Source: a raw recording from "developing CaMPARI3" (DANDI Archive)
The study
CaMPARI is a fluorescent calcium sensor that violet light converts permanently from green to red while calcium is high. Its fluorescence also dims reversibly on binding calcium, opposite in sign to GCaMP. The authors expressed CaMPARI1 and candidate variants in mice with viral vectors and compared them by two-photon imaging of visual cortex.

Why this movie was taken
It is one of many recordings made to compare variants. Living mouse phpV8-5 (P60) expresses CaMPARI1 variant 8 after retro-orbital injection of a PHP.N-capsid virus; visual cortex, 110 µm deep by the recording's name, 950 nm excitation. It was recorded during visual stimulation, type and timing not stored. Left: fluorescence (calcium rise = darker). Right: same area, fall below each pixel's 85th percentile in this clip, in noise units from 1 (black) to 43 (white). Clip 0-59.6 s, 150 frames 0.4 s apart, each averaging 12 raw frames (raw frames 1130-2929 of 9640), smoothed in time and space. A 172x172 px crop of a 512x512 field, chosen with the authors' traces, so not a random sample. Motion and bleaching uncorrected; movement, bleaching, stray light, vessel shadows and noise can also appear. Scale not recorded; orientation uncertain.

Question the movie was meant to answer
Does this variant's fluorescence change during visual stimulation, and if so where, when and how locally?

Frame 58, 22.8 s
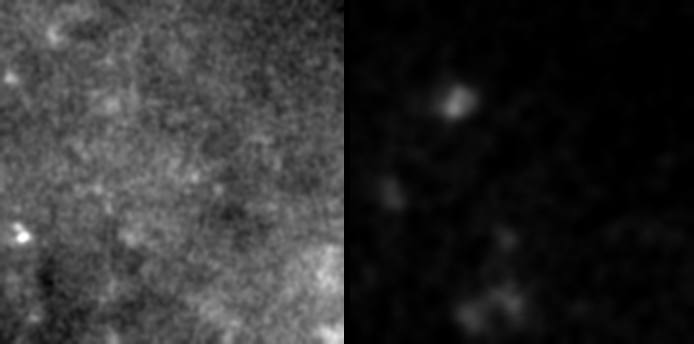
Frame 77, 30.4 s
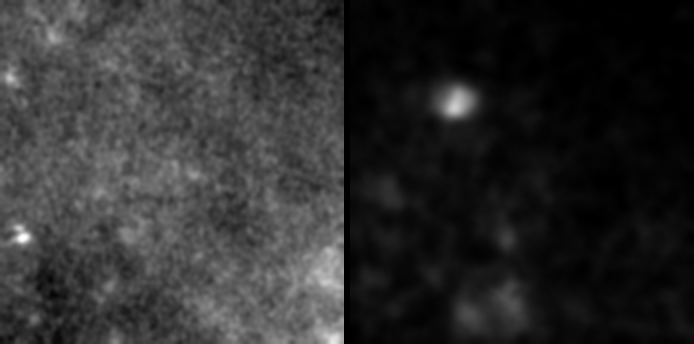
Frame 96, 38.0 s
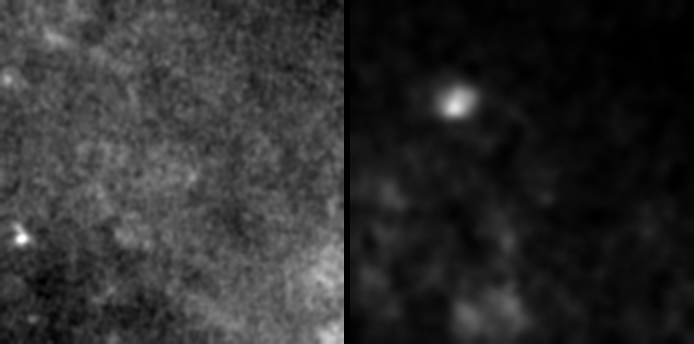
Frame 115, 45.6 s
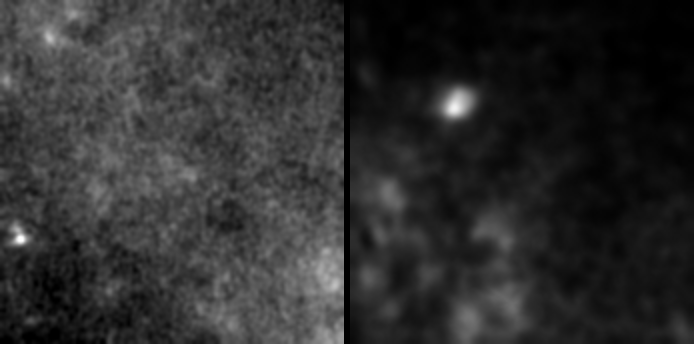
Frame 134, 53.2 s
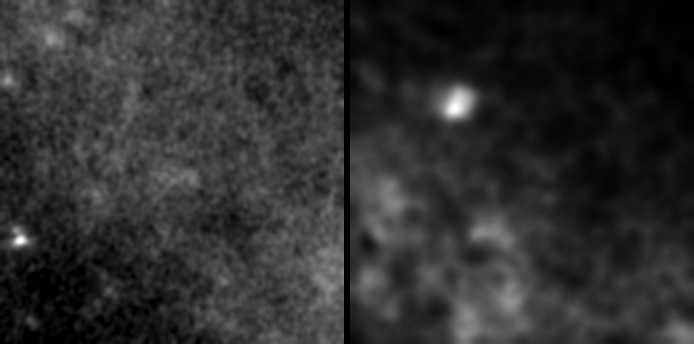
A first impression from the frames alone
One bright cell body loses all its visible excess signal in about 6 s, in place, and never regains it. The body stands clear of the neuropil until about 19 s, is half gone near 21 s, and matches the surround from about 25-26 s to the end. The compact fall stays in one place with a sharp border, while neighbouring neuropil hardly changes at that moment. An ordinary spike burst should recover within a few release times of the parent sensor (time constant about 3.4 s, PMC6202339). Sustained calcium overload, loss of soluble sensor through a failing membrane, or a local axial displacement could each give a one-way loss (inference). The summary reports a similar loss in another clip of this mouse, which makes a rare cell-failure event worth testing. If such events are common, they would contaminate comparisons between variants.

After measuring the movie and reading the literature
A cortical cell fades and does not return
In a living mouse's visual cortex a bright cell fades into its surroundings in about six seconds and does not come back in the next half minute; another cell in a second clip of the same mouse does likewise, which suggests failing cells, although a change of focus is not fully excluded.

Cause and mechanism are untested: there is no membrane dye, static marker, z-stack or later raw frame. What is seen is this. One bright body exceeds its surround by about 139 raw units until 16 s, is half gone near 21 s and gone by 25.6 s. For the remaining 34 s its excess is zero within noise, and its image template is gone (residual 0.01, null SD 0.07). Dividing out local background, with either of two assumed offsets, leaves the result unchanged.

The first reader described a quiet neighbourhood. It is not. A small spot and a diffuse patch lose their contrast at about 17 and 15 s, and a round body goes at 42-45 s. The last coincides with a 1 px shift, so it counts for little. In all, 5 of 21 eligible bright peaks are lost one-way, several of them not clearly cells.

In the second clip of the same mouse one ring-shaped soma is lost within about 4 s, while the texture around it stays (correlation 0.95). In four clips of three other mice, 0 of 134 eligible peaks are lost. Both V8-5 excerpts were chosen for their clearest dip, so these are not rates; temporal smoothing of 0.4 s and averaging of 12 frames cannot make a 6 s step or its persistence, but they may round its edges. Field selection could favour such events, not create them.

Measurements against my reading: texture around the main body keeps only 0.54 of its amplitude, one or two local gains appear, and no dark hole is left. These would fit a change of plane, to which I give 15-20% in the main clip. The second clip's soma is the stronger case against it. Field dimming is no predictor, because V12-6 dims without losses.

Ordinary activity fits poorly: 34 s is about ten release times of the parent sensor, and published responses are near a tenth of baseline. I infer cell failure, about 65%, either calcium held high or soluble sensor lost. The pixels cannot separate these. Laser dose, preparation and seizure-like depolarization are all open as causes.

The nearest paper opened shows calcium overload in deliberately killed neurons in vivo. What is left as new is an unprompted loss in seconds during routine CaMPARI imaging, in two cells of one mouse. No source paper was found. The practical value is a warning: such events would pass as very large responses in a comparison of variants. The remaining raw frames, a static marker, a membrane-impermeant dye and a z-stack would decide.

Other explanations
1. Axial displacement or local tissue deformation, about 15-20% for the main clip. For: blurred body, no dark hole, texture slope 0.54 around it, one or two gains, later 1-2 px drift. Against: 0.1 px in-plane shift at the loss; stable texture elsewhere; staggered losses; second clip's soma lost with annulus correlation 0.95.
2. Prolonged physiological activity, about 10%. For: the sensor dims with calcium, stimulus times unknown, recovery could follow in unseen frames. Against: 34 s without recovery is about ten release times of the parent sensor (koff 0.29 per s); published CaMPARI1 V1 responses have a median near -0.105 dF/F.
3. Photobleaching, under 5%. For: the field declines. Against: abrupt onset at 19 s, about 120 units lost in 6 s under the same scan.
4. Shadow, power loss, display floor or clipping, under 3%. Against: compact and in place; other points keep contrast; same result with two offsets.
5. Spreading depolarization or seizure as an upstream cause: not excluded, not tested. No moving front was seen in the block map.

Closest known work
Nearest opened: PMC5501159 (passages read). Same: in vivo two-photon imaging of dying neurons with sustained calcium rise in GCaMP6s and later sensor redistribution; its introduction says other ablation methods cause necrotic death with spilling of contents. Differs: deliberate dye-based killing with hours' delay. Left as new: unprompted, complete loss over 4-6 s during routine imaging with a dimming sensor, in two cells of one mouse.
PMC11232372 (passages read): calcium-filled neurons and cell death, in neonatal slices; no sudden sensor loss in the passages read.
PMC6202339 (passages read): CaMPARI1 kinetics and range, used as yardstick; no one-way loss in the passages read.
PMC9871923 (passages read): CaMPARI dimming in mouse V1 at 950 nm; small stimulus responses; local AAV injection; no loss in the passages read.
PMC6329792 (passages read): laser-damage limits for three-photon imaging of mouse visual cortex.
PMC3137632 (opening only): spreading depolarization and dendritic injury; a lead only.

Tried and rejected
Claim of 'no local gains' from the raw-unit detector: withdrawn, since the background-normalised test finds one or two. Claim of four further cell losses: narrowed to two better supported sites and one confounded by motion. Sweep across the body: none. Template residual and nucleus-ring contrast as tests of saturation versus leak: too noisy or background-limited. Halo of released sensor: none, though dilution could hide it. Moving front of dimming: only a gradient toward lower left. Dip ranking by minimum in other clips: noise-dominated, replaced. Bright-pair excess with clipped pixels: replaced by its unclipped flank.

